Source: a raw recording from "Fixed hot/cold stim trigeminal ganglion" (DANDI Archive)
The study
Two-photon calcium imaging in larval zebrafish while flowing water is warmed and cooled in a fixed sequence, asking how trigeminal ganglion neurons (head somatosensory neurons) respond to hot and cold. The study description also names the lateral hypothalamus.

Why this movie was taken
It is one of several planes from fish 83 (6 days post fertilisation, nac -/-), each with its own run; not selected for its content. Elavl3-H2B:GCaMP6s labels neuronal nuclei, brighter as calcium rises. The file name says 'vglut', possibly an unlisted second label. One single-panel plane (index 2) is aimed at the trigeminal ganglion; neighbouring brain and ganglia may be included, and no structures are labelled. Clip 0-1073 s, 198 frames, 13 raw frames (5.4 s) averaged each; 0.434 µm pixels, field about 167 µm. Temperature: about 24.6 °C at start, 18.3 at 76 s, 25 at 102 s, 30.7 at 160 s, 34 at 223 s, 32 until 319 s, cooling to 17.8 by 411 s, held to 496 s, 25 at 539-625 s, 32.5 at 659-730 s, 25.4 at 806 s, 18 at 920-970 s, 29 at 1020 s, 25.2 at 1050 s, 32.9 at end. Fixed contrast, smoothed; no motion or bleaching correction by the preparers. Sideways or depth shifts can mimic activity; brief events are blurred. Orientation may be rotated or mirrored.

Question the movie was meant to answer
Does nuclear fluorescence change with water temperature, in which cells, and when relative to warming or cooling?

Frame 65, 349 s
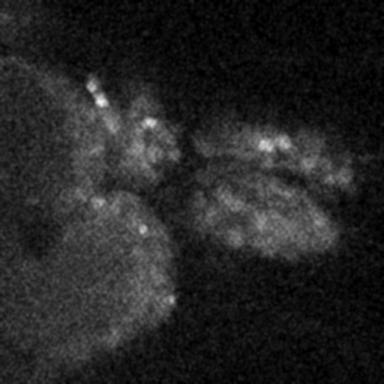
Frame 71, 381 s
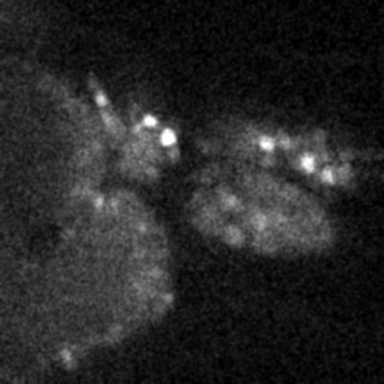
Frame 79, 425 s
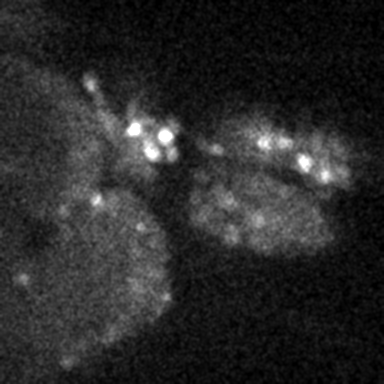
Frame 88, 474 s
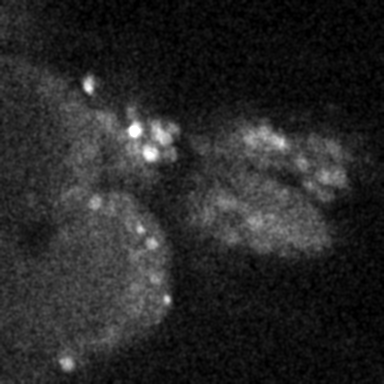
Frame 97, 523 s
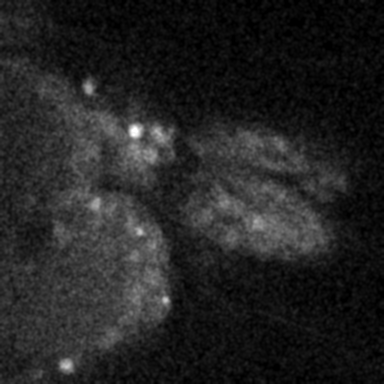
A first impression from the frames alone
Neighbouring neurons split one cold stimulus into fall, level and a mixture. Seen: the edge neuron is bright while the water falls and fades each time cooling stops or slows (414-425, 822-850, 926-948 s), at about 18, 25 and 18 °C. The outer-margin and deeper neurons stay intense through both cold holds. The neuron facing the faint group responds strongly, then relaxes partway. The oval ganglion keeps its nuclear pattern throughout, which argues against a depth artefact. Inference: change and level of cold are carried by separate cells within one group only a few nuclei across.

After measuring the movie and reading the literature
Adjacent cold-sensing nerve cells: cooling versus sustained cold
In one young zebrafish, a nerve cell in a cluster beside the brain lit up while the water was cooling and went dark when cooling stopped or slowed, while two cells in the same cluster stayed lit during the cold, although most cold-responding cells lay in between.

First, what is missing: no static nuclear label, no unclipped data, no deconvolution, no varied cooling steps, and no convincing repeat in another fish (0 of 2). The claim is about four cells in one larva.

When water cools, a small cluster of nuclei beside the brain brightens. The edge neuron brightens during three falls and fades in 3 of 3 cases when cooling stops or slows, near 18, 25 and 18 °C, each with a time constant of about 20 s, perhaps mostly indicator decay. An outer neuron about 7 µm away and a deeper one about 14 µm away stay bright longer; the one facing the faint group peaks and settles. So neighbouring cells do answer one stimulus differently.

The strict reading, change in one cell and level in another, is weaker. The outer and deeper cells are clipped; saturated area and a censored fit show both relaxing during the 85 s hold. Of 29 cells responding in both holds, 3 are fall-type, 4 level-type (two probably one cell) and 21 intermediate; shifted traces give about 1 of each. The edge neuron hardly answered the first fall although the third was nearly identical, and it stayed partly bright near 32 °C with the water almost steady. Graded adaptation fits better (about 70%).

Could the recording have produced it? Movement is the serious threat, because depth follows warming and cooling, and the oval does not keep its pattern throughout. In frames of equal depth index, edge is 94-100 in falls and 39-47 afterwards. Tissue at the cluster's base matches the fall-2 image at 0.97 in early hold 2 and in the first fall, while edge goes from 99 to 36 and 32; the measure does detect movement, dropping to 0.74 in warmth. Matches slip slightly late in the holds (0.94). Averaging 5.4 s a frame blurs onsets but cannot make a fade in one cell only; fixed contrast did flatten the bright cells.

Plane 1 of the same fish, a separate run, has 6 fall-type and 4 level-type of 44 cells (null 1.4 and 1.5), some possibly shared with the main plane. Planes 4 and 5 are inconclusive; fish 45 has no fall-type cell and fish 48's are unconvincing. The degree of adaptation repeats between holds in 4 of 4 planes of this fish and in neither other fish.

Transient and sustained cool responses are known in mouse cortex and afferents (PMC9946826; PMC5492152). What remains is a side-by-side example in a larval fish cluster, presumed trigeminal, with mechanism untested. The weak first response is a lead only.

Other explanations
1. Movement. Depth follows warming and cooling in this movie, so it could mimic a rate signal. Against: in oval-index bin 0.66-0.68 edge is 94-100 in falls and 39-47 afterwards; cluster-base and nearby brain matches agree. For it: late in holds the matches to fall 2 do slip (0.94 cluster base, 0.90 brain), and there is no static nuclear label. About 8% as main cause.
2. Clipping makes relaxing cells look constant. True for outer and deeper; it cannot make edge fade.
3. Slow nuclear indicator at 18 °C. Can stretch outer and deeper, and edge's 20 s decay may be mostly the indicator. It cannot by itself make neighbours differ, but the kinetics may differ between cells. Deconvolution was not done.
4. Temperature band tuning. Against: edge is off at 24.5 °C (850 s) and on both above it (27-25 °C) and below it (20-18 °C).
5. Sensitisation, earlier warmth or time in the run: explains the weak first fall, not the fades.

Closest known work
Nearest: PMC9946826 (opened, passages). Mouse cortex: cool responses divide into transient and sustained neurons by a duration index; it states that afferents already show transient A-delta and sustained C-fibre cool responses. Same: the split. Differs: mouse, cortex, fast steps.
PMC5492152 (opened, passages): mouse skin cold fibres with static responses, and in TRPM8 knockouts a dynamic type (static part 23%). Same: primary afferents differing in adaptation. Differs: single fibres, no ganglion layout.
PMC10572325 (opened, passages): fly larval cold nociceptors carry rate and level in one cell class. PMC10641456 (opened, passages): fly larval cooling sensitivity. PMC8320254, PMC4851551: search results only. Zebrafish trigeminal heat work (Haesemeyer and colleagues) is recalled, not found and not opened.
Left as new: seeing the difference side by side in one cluster of a larval fish, in one animal.

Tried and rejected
Whole-field registration: parts of the field move differently, so cells were followed individually. Registration on the cluster itself: active nuclei dominate. Movement as sole cause: rejected by checks. Display brightness as a test of 'sustained': rejected for clipping. Censored fit: noisy where cells overlap (the deeper cell's amplitude especially). Automatic sort: includes noise and constantly bright spots, and found few cells above its null. Fifth nucleus: too faint. Not possible here: unclipped raw data, a static label, axon tracing, varied cooling speeds.

